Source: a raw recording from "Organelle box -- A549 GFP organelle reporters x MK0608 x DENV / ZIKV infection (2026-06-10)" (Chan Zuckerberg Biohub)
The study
Live A549 human lung adenocarcinoma cells carrying one GFP organelle marker and one mCherry virus reporter are filmed with or without dengue or Zika virus, and with MK-0608 (blocks viral genome replication) or its solvent DMSO.

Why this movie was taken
It is one field of the uninfected, DMSO (vehicle) control, well 011; nobody chose it for what it shows. Top left: GFP-SEC61B (endoplasmic reticulum marker), a maximum projection that may not span the whole cell depth. Top right: label-free phase, one plane. Bottom left: mCherry pAL40, a DENV infection sensor. From general knowledge, not the record, such sensors are anchored in the ER and move into the nucleus once the viral protease cuts them. Bottom right: merge, GFP green, mCherry magenta. Spinning-disk confocal, 0.352 µm per pixel. Four frames, at 0, 6, 12 and 18 h after the first; cells can move, divide or detach unseen between them. Fluorescence has gamma 0.7, fixed contrast, and can saturate; bleaching, drift and focus are uncorrected. Fields of one well may overlap and are not independent replicates.

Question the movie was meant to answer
Without virus or drug, how do the cells, the ER marker and the sensor look, and does anything change over 18 h?

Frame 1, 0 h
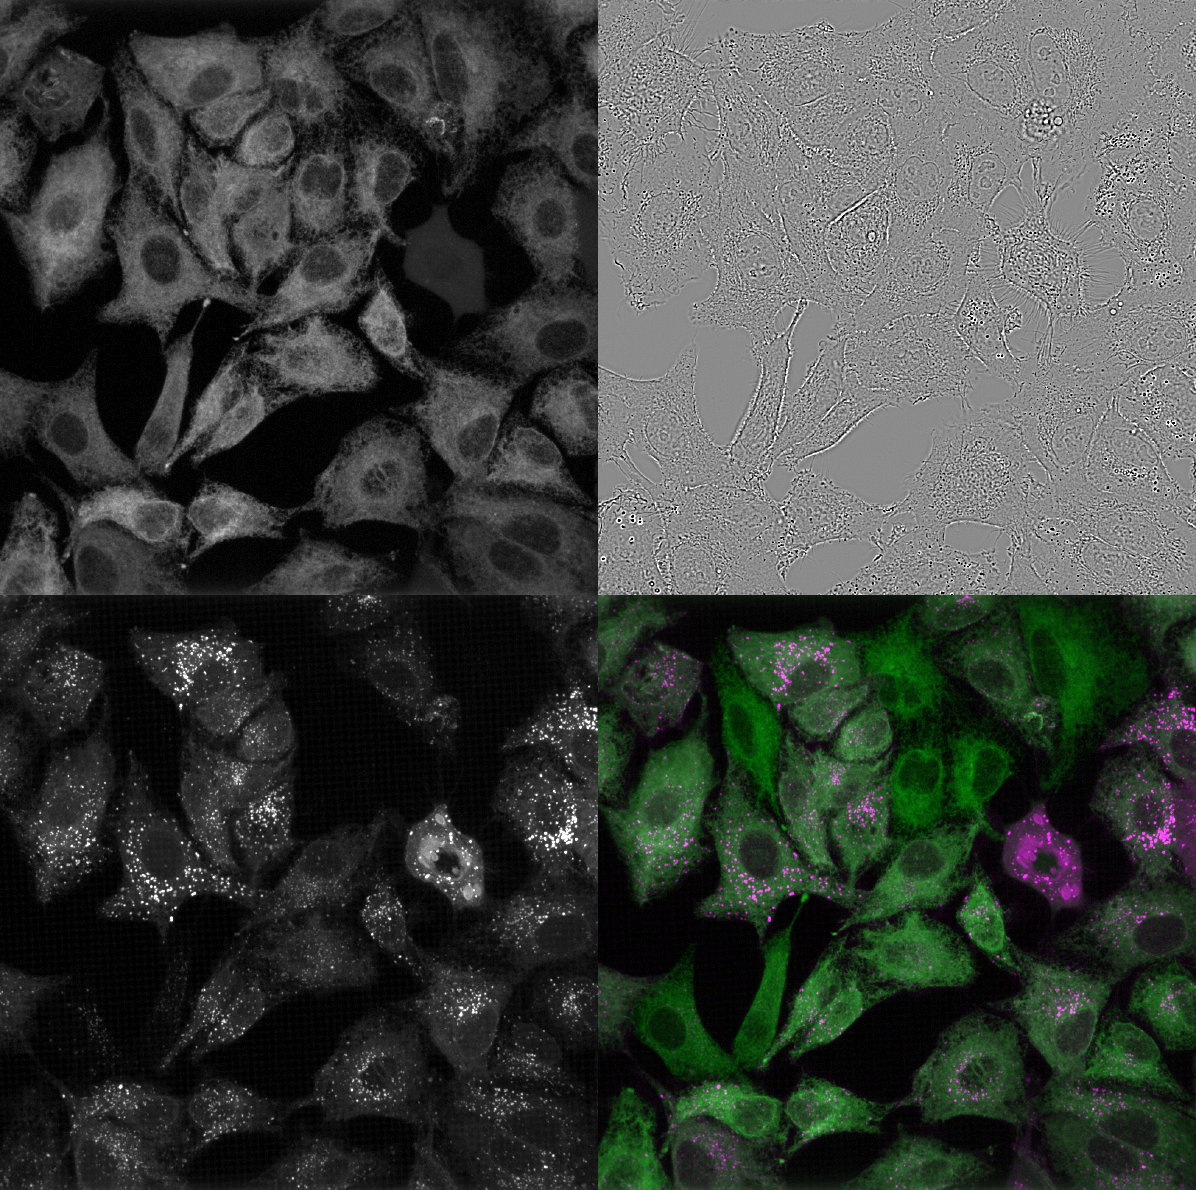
These A549 lung carcinoma cells carry two reporters. SEC61B, part of the ER's protein-import channel, marks the membrane network where secretory proteins are made and where dengue and Zika build their replication sites. The mCherry sensor presumably stays tethered to the ER until a viral protease cuts it and lets it enter the nucleus, as in a published sensor of similar design [PMC9640912]. With no virus and only DMSO, this well tests how steady the ER and sensor are on their own, and so what counts as background.

Most cells are well spread and touching, with open gaps (about 15% of the field) still available for growth. SEC61B forms a continuous network, dense around the nucleus, outlining the nuclear envelope and thinning into lacy tubules at the edges. The culture is already dividing: in two still-flat cells the smooth nuclear oval has been replaced by irregular dark patches with folds of SEC61B membrane between them, as expected around mitotic entry when the envelope breaks down around condensing chromosomes.

The sensor is mostly cytoplasmic, and no interphase nucleus clearly stands out above its cytoplasm, as expected without protease. Many cells also hold bright sensor puncta with no matching SEC61B, probably mCherry persisting in lysosomes, though aggregates are possible. Several cells have almost no sensor, so they could not report infection. One contracted cell, fringed by retraction fibres, has intense sensor around a small dark centre but only faint, structureless GFP; it may express little or no SEC61B. Its contraction could be stress or rounding for division, since retraction fibres form in both.

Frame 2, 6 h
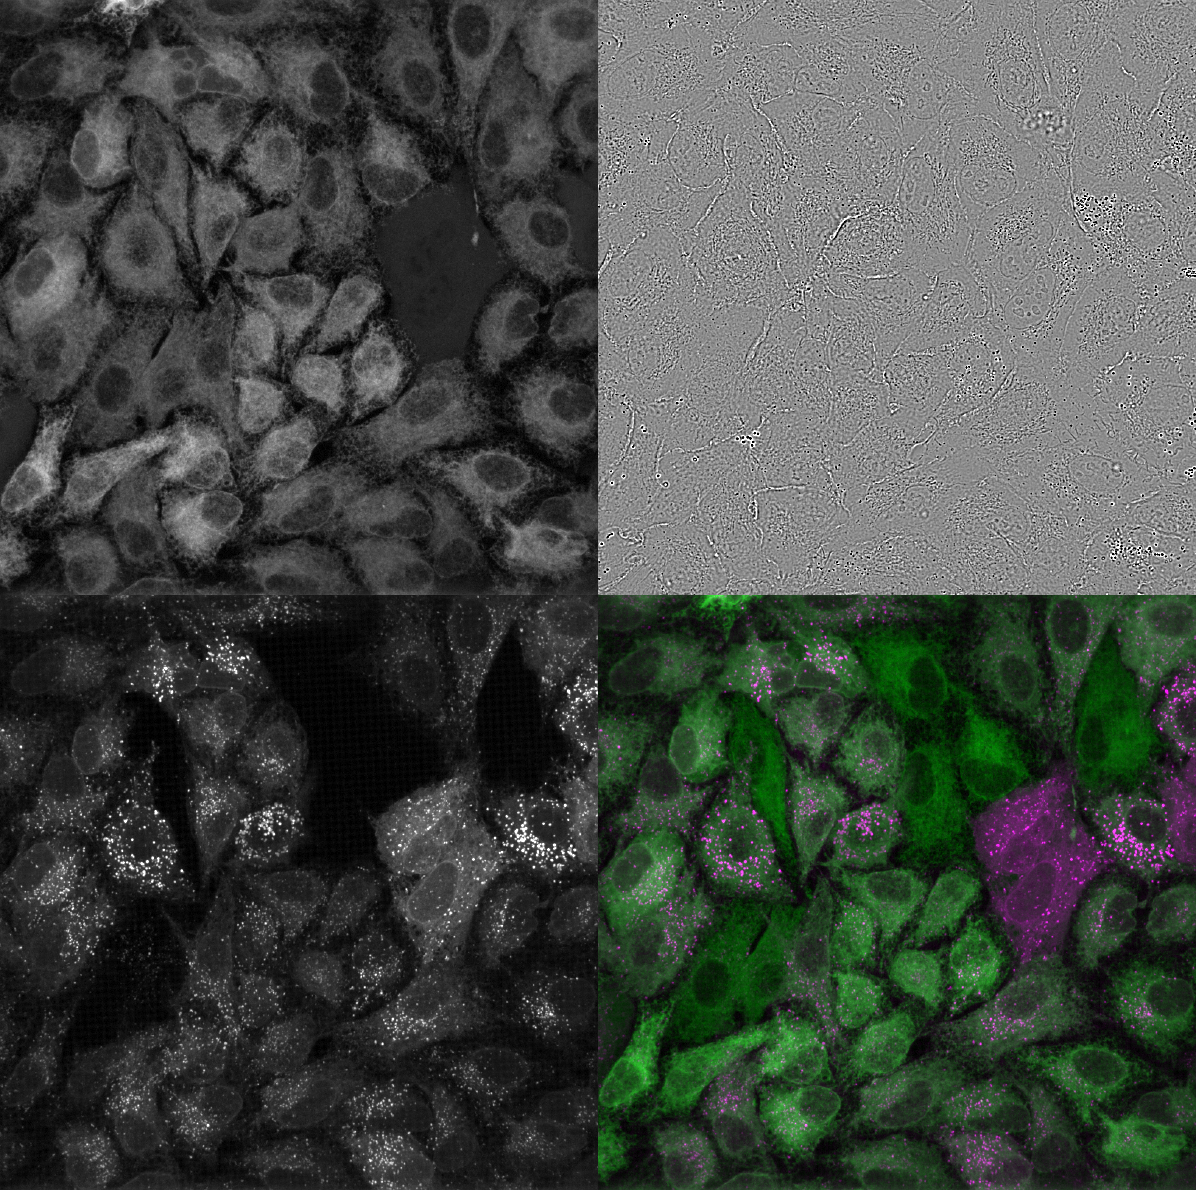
The uninfected cells have closed the open gaps, from about 15% of the field to almost none, and become a nearly continuous sheet through spreading, migration and division. Compact cells with concentrated SEC61B signal now crowd former open space, and some are plausibly recent daughters of cells like the two near mitotic entry at 0 h. The ER still runs from a dense perinuclear zone to a lacy periphery, so crowding changed cell shape without visibly reorganising the network.

One division is strongly suggested by its product: a large puncta-rich cell with a single nucleus has been replaced by two adjoining puncta-rich cells, which probably shared out its puncta. One of them holds several small round nuclei, each with its own SEC61B rim, where one nucleus is expected. Chromosomes that segregate badly are known to end up in such micronuclei [PMC9066052], so this was probably a faulty mitosis.

The contracted, sensor-rich cell has apparently given way to a broad, flat area more than three times larger, with two nuclei and still almost no SEC61B signal. It may have divided, or a binucleate cell may have spread. This weakens the idea that it was failing, and suggests it simply lacks the GFP marker. Sensor there is now more diffuse, with puncta, but the nuclei are no brighter than the cytoplasm. Faint sensor rims around several nuclei fit an ER and nuclear-envelope anchor. Puncta persist and sensor-poor cells remain, so neither reports infection.

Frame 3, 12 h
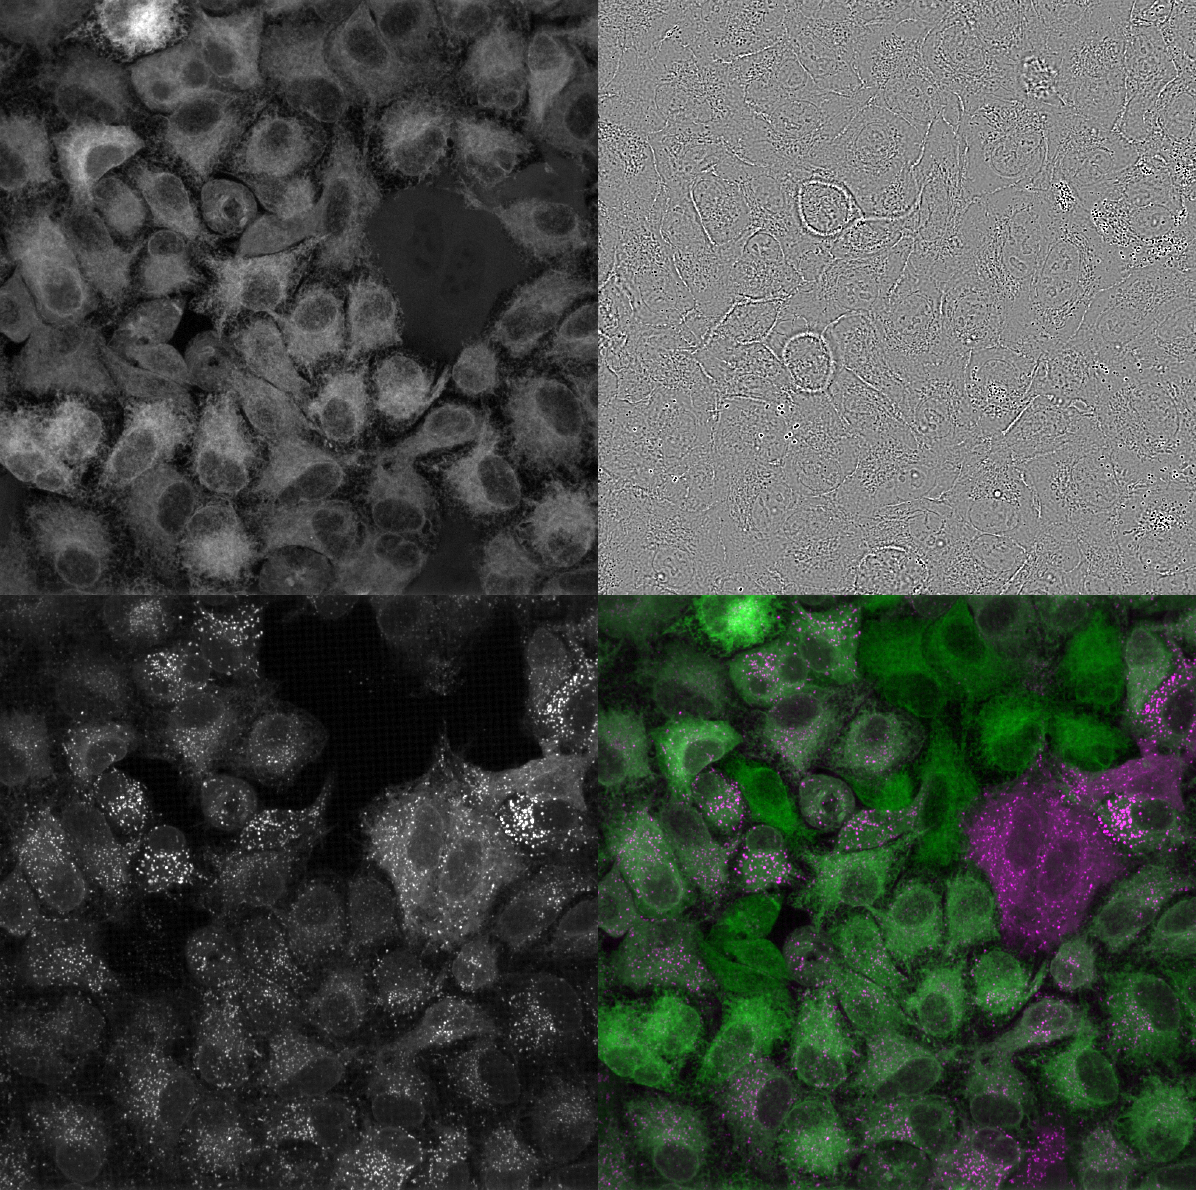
The uninfected cells are still proliferating, and mitosis is now visible in fully rounded cells. Two cells within the sheet have rounded up with sharp phase rims, and SEC61B surrounds an irregular dark centre instead of a smooth oval nucleus. This fits condensed chromosomes and spindle in a zone that ER membrane does not enter after envelope breakdown, as GFP-SEC61B shows in other human cells [PMC9066052], and puts them before anaphase. A third rounded cell at the field edge is probably similar. Interphase cells keep their perinuclear-to-lacy ER, so growth is reshaping individual cells without changing the network generally. The cell that held several small nuclei at 6 h survives, with two small round nuclei still visible.

The sensor-rich, SEC61B-poor area still holds two closely apposed nuclei with no clear boundary between them, so one binucleate cell and two tightly joined daughters remain equally open. A second cell with the same imbalance, probably the one at the field edge at 6 h, now adjoins it, so not every such cell need come from the first. Nuclei here are no brighter than the cytoplasm, so abundant sensor alone does not mimic cleavage. In mitotic cells, however, losing the envelope removes the nucleus–cytoplasm distinction the readout needs, so they should be excluded from infection scoring. Puncta and sensor-poor cells persist.

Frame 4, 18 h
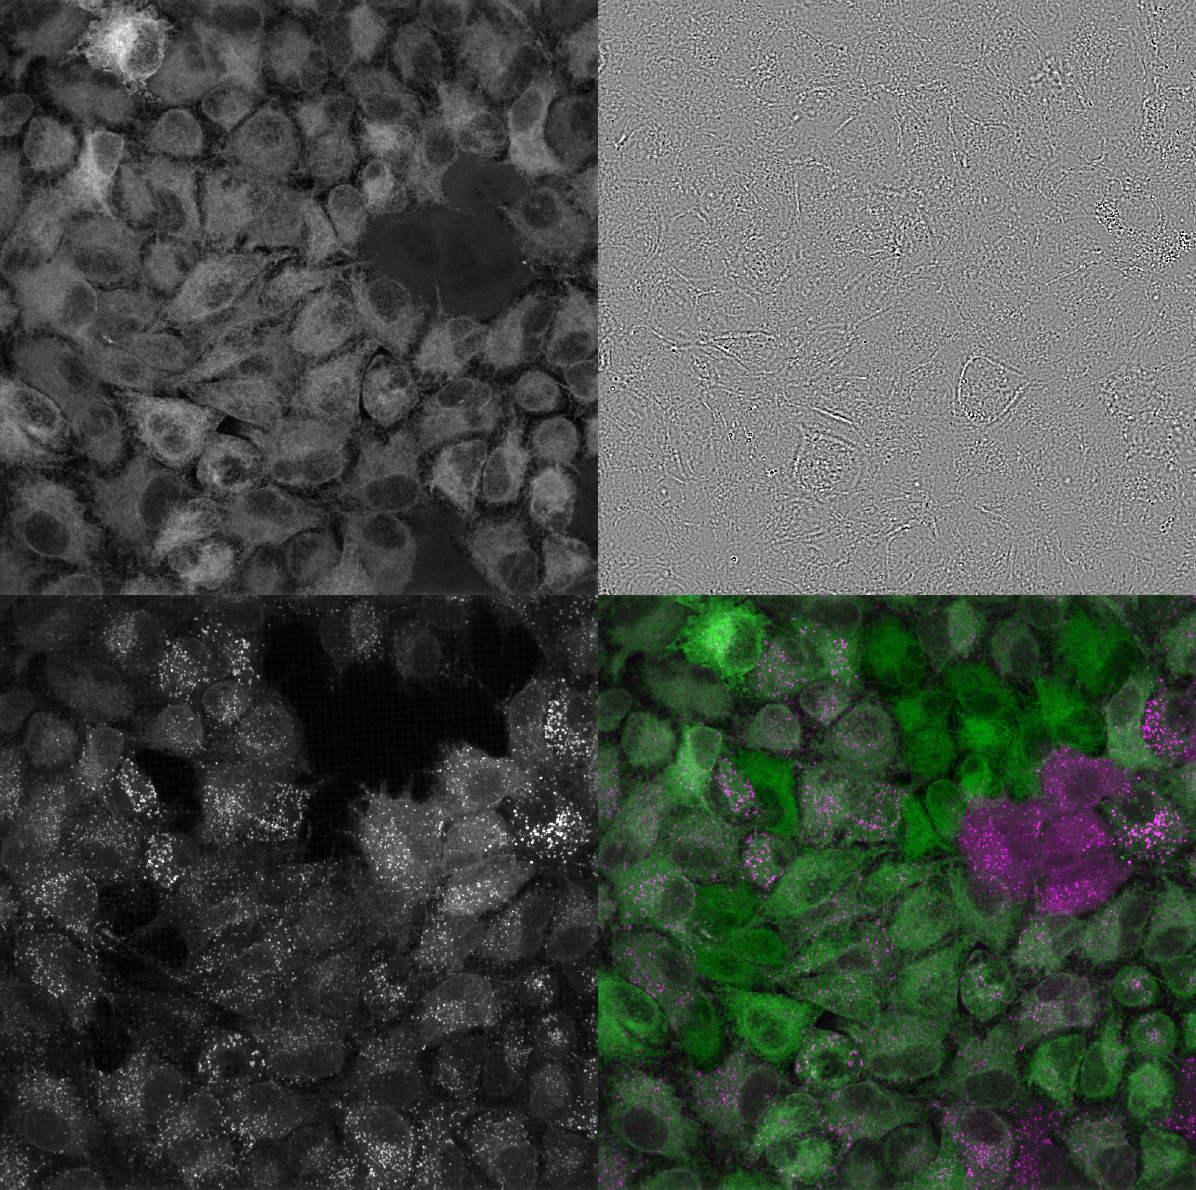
The uninfected sheet is still dividing and packing tighter; by rough eye count it holds about twice the cells present at 0 h. The two cells in mitosis at 12 h appear to have left that state, and another is now rounded, with SEC61B around an irregular dark centre and sensor puncta pushed out to a peripheral ring, again fitting mitosis. A second rounded cell has an off-centre dark patch and scattered puncta, so it is a less certain case. Their weaker phase rims mean little, because the whole phase plane is softer here.

The sensor-rich, SEC61B-poor area has become several compact cells with visible boundaries. The uppermost is probably the neighbour present at 12 h; the rest now hold three nuclei where there were two, so a nucleus was added, most simply by an unseen division. Because the area hardly grew, its cells became more compact. Reporter imbalance probably passes to daughters, as the sensor-poor, SEC61B-positive cells also remain clustered and look more numerous and compact.

Interphase ER keeps its perinuclear-to-lacy form, and no interphase nucleus clearly stands out for sensor. Over 18 h, this field's background is growth, puncta and uneven expression, without visible sensor activation.

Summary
These uninfected A549 cells grew from a gapped culture into a packed sheet while keeping their ER form and apparently an uncleaved sensor. At 0 h, gaps covered about 15% of the field, and two flat cells with SEC61B folds among irregular dark patches were probably entering mitosis. By 6 h, spreading, migration and division had closed the gaps; one puncta-rich cell had been replaced by two. At 12 h, two rounded cells had SEC61B around irregular dark centres, as expected when chromosomes and spindle exclude ER membrane; at 18 h one cell looked clearly similar and another possibly so. Interphase ER stayed dense around the nucleus and lacy outward as cells became compact.

The sensor, probably held on ER membrane until a viral protease frees it, stayed mostly cytoplasmic, with faint nuclear rims and many puncta. One SEC61B-poor, sensor-rich cell at 0 h was followed by a two-nucleus region at 6 and 12 h, then by three nuclei in compact cells, plus a similar neighbour, at 18 h. That suggests a dividing lineage, although no division there was seen.

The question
Largely answered for this field. Without virus or drug, interphase SEC61B forms a perinuclear-to-lacy network in all four frames. Where nuclei could be outlined automatically, the sensor inside was typically 0.6 to 0.7 of that just outside at every time, and the few higher ratios came from cells with almost no sensor. Another field of the same well behaved alike, whereas in a dengue-infected field of the same experiment most nuclei were bright with sensor by 12 h, so an unchanged readout here is informative. What changes is density (0 to 6 h) and compactness (to 18 h), with mitoses at 0, 12 and 18 h. Sensor-poor cells could hide infection, while puncta and mitotic cells could confuse scoring. Puncta became more numerous as cells crowded and the brightest became dimmer, but bleaching, thickness and focus are uncontrolled. Six-hour gaps hide brief events and leave lineages uncertain. Without a no-DMSO comparison or independent wells, a DMSO effect or false-positive rate cannot be given.

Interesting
Reporter imbalance looks heritable: sensor-poor, SEC61B-positive cells and sensor-rich, SEC61B-poor cells stay in patches that seem to gain cells. SEC61B-poor cells also sit elsewhere at the field edges, some with less sensor, so the loss arose more than once or was present in a mixed starting population. I am moderately sure of the patches, less of their cause; frequent imaging with a nuclear label, then sorting and genotyping, would test it.

One cell at 6 h holds several small nuclei, each rimmed by SEC61B, and still has two at 12 h. It adjoins a likely sister where a single-nucleus cell stood at 0 h, so faulty chromosome segregation is probable [PMC9066052]. A chromosome label would test it. Such nuclei could mislead automated scoring.

Some cells near the right edge with large sensor puncta also contain conspicuous phase-dense granules from 0 to 18 h, but equally puncta-rich cells elsewhere lack them. The puncta are plausibly lysosomes, where mCherry is known to keep fluorescing [PMC3931630]; the granules may be lipid droplets or a separate compartment. LAMP1 and neutral-lipid staining would help.

One cell at the upper edge has exceptionally strong SEC61B from 6 h, when it is partly in view, to 18 h, massed beside the nucleus at 12 and 18 h with a lacy or ragged fringe. Overexpression or ER stress could explain it. Confidence is low; a second ER marker and a stress reporter would separate these.

